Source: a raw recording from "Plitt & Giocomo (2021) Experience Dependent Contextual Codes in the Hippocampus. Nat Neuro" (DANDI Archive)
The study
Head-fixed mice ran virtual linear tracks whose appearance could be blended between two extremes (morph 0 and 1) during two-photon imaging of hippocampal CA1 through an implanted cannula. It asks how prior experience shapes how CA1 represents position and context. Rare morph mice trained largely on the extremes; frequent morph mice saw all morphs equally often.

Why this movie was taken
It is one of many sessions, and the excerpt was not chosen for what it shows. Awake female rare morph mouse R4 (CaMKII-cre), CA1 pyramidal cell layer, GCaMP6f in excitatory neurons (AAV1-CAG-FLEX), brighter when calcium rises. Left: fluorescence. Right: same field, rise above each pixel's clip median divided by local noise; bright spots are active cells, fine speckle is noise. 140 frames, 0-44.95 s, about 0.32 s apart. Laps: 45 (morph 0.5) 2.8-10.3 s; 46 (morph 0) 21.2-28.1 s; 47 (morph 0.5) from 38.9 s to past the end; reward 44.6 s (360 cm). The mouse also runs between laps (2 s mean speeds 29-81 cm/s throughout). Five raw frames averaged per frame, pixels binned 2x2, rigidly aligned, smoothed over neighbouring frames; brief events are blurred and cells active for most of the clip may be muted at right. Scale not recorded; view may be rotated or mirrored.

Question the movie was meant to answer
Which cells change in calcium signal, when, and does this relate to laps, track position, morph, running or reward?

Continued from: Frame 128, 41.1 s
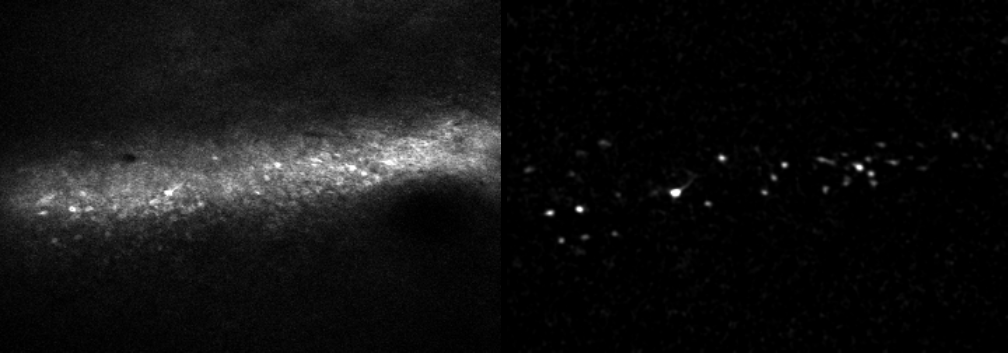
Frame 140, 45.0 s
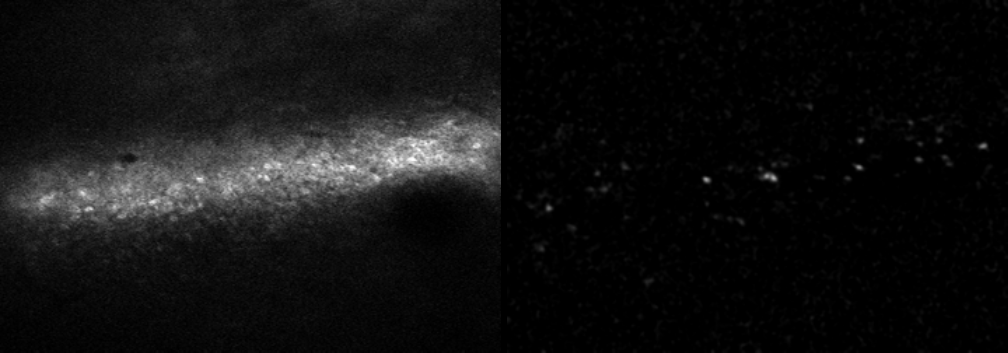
CA1 hands activity through lap 47 to a weaker, more scattered set as the mouse nears reward at 44.6 s. The neuron with the oblique process again loses signal there first: the process is gone by 42.0 s, while its soma stays strong to 42.4 s and fades over the next one to two seconds. This matches the neuron beside the dark gap and again suggests faster calcium clearance in thin dendrites.

Cells from earlier laps now recur at similar positions. A lower-edge soma toward the far end peaks at 42.4-43.0 s (about 215-255 cm), having peaked near 275 cm in lap 45, and one above the gap is strong to 43.7 s, peaking near 255 cm as against 220 cm in lap 46. Both drop before reward. Across the whole sequence, lap 47 resembles lap 45 at matching positions far more than chance shifts allow, which supports place coding, though time since lap start was similar too.

A mid-layer soma is clear by 43.0 s and persists to 45.0 s. A small cluster is faint at 44.0 s and strengthens; at least two of its cells were also active at 7.8-8.4 s, near the same position in lap 45. That lap had no reward, so reward delivery is unlikely to drive them. A source at the layer's end above the gap is newly clear at 45.0 s. With only about 0.4 s after reward, no population-wide response is visible and a slower one cannot be excluded.

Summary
CA1 pyramidal neurons take turns being active: a small fraction fires, calcium enters each cell, and GCaMP6f brightens, then fades as calcium is cleared. The active set at 0.0 s had been almost wholly replaced by 3.9 s, soon after lap 45 began, and further groups followed through the lap. Turnover continued between laps, with a dendrite-like process at 14.9-17.5 s. Activity was sparse around the start of lap 46 (21.2 s), rose by 22.3 s with new cells, thinned near 25.5 s and rebuilt. Another handoff spanned that lap's end (27.8-29.4 s), and lap 47 brought a further change by 39.5-40.7 s, then weaker activity at 45.0 s. Cells switched at staggered times, probably because each received its own balance of excitation and inhibition; the layer never brightened as a whole. Beneath this turnover lay a strong division: cells active on the track and cells active between laps were largely different populations.

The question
The movie answers much of this. Different cells change at different times, and whether the mouse is on a lap matters most: of about 240 active sources, only 8 were strong both well inside laps and well between them, against about 39 expected by chance. Position is supported. Laps 45 and 47 shared 11 strong cells (about 4 expected), and population patterns at matching positions correlated at 0.33, more than for any time shift. The two pairings with lap 46 were weaker (0.17 and 0.19) but also exceeded shifts. Examples are a soma active at 6.5 and 23.6 s, and one at 3.9 and 40.4 s. Time since lap start fits the two 0.5 laps about as well, because the runs were alike. Morph is suggestive only: the two 0.5 laps match best although the morph 0 lap lies between them, so steady drift is unlikely, but there is one lap at morph 0 and the difference is uncertain. Speed, in 2 s means, tracked neither the number of active cells nor turnover. Reward is unresolved, with only 0.4 s after it; the cluster near it includes cells also active there in unrewarded lap 45.

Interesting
First, in two neurons the process lost signal before the soma (15.2-18.1 s, over two bursts, and 40.7-42.4 s). They rose together, then the process fell below a tenth of its peak while the soma kept over four-fifths. Noise alone cannot explain this, though the brightest somatic frames were near the display limit. Thin dendrites may clear calcium faster, or later spikes may invade them less. Faster imaging of sparsely labelled cells, with dendritic voltage recording, would test this.

Second, between-lap cells formed their own, less orderly sequence. One soma active at 14.9-21.3 s fell silent on lap 46 and returned at 28.5 s; others recurred just before lap 47. Yet order did not repeat at matching delays after the two laps. In virtual tasks without rich landmarks CA1 can encode time or distance (PMC12712063), but a simple timer from lap end does not fit here; cues or distance may. Many intervals, including in darkness, would separate these.

Third, all three laps showed marked turnover near 310-390 cm (7.8-8.7, 25.2-26.2 and about 43.7-44.6 s). An unlisted landmark or reward expectation may reset the active set. Confidence is moderate with three laps; moving the landmark or reward would test it.

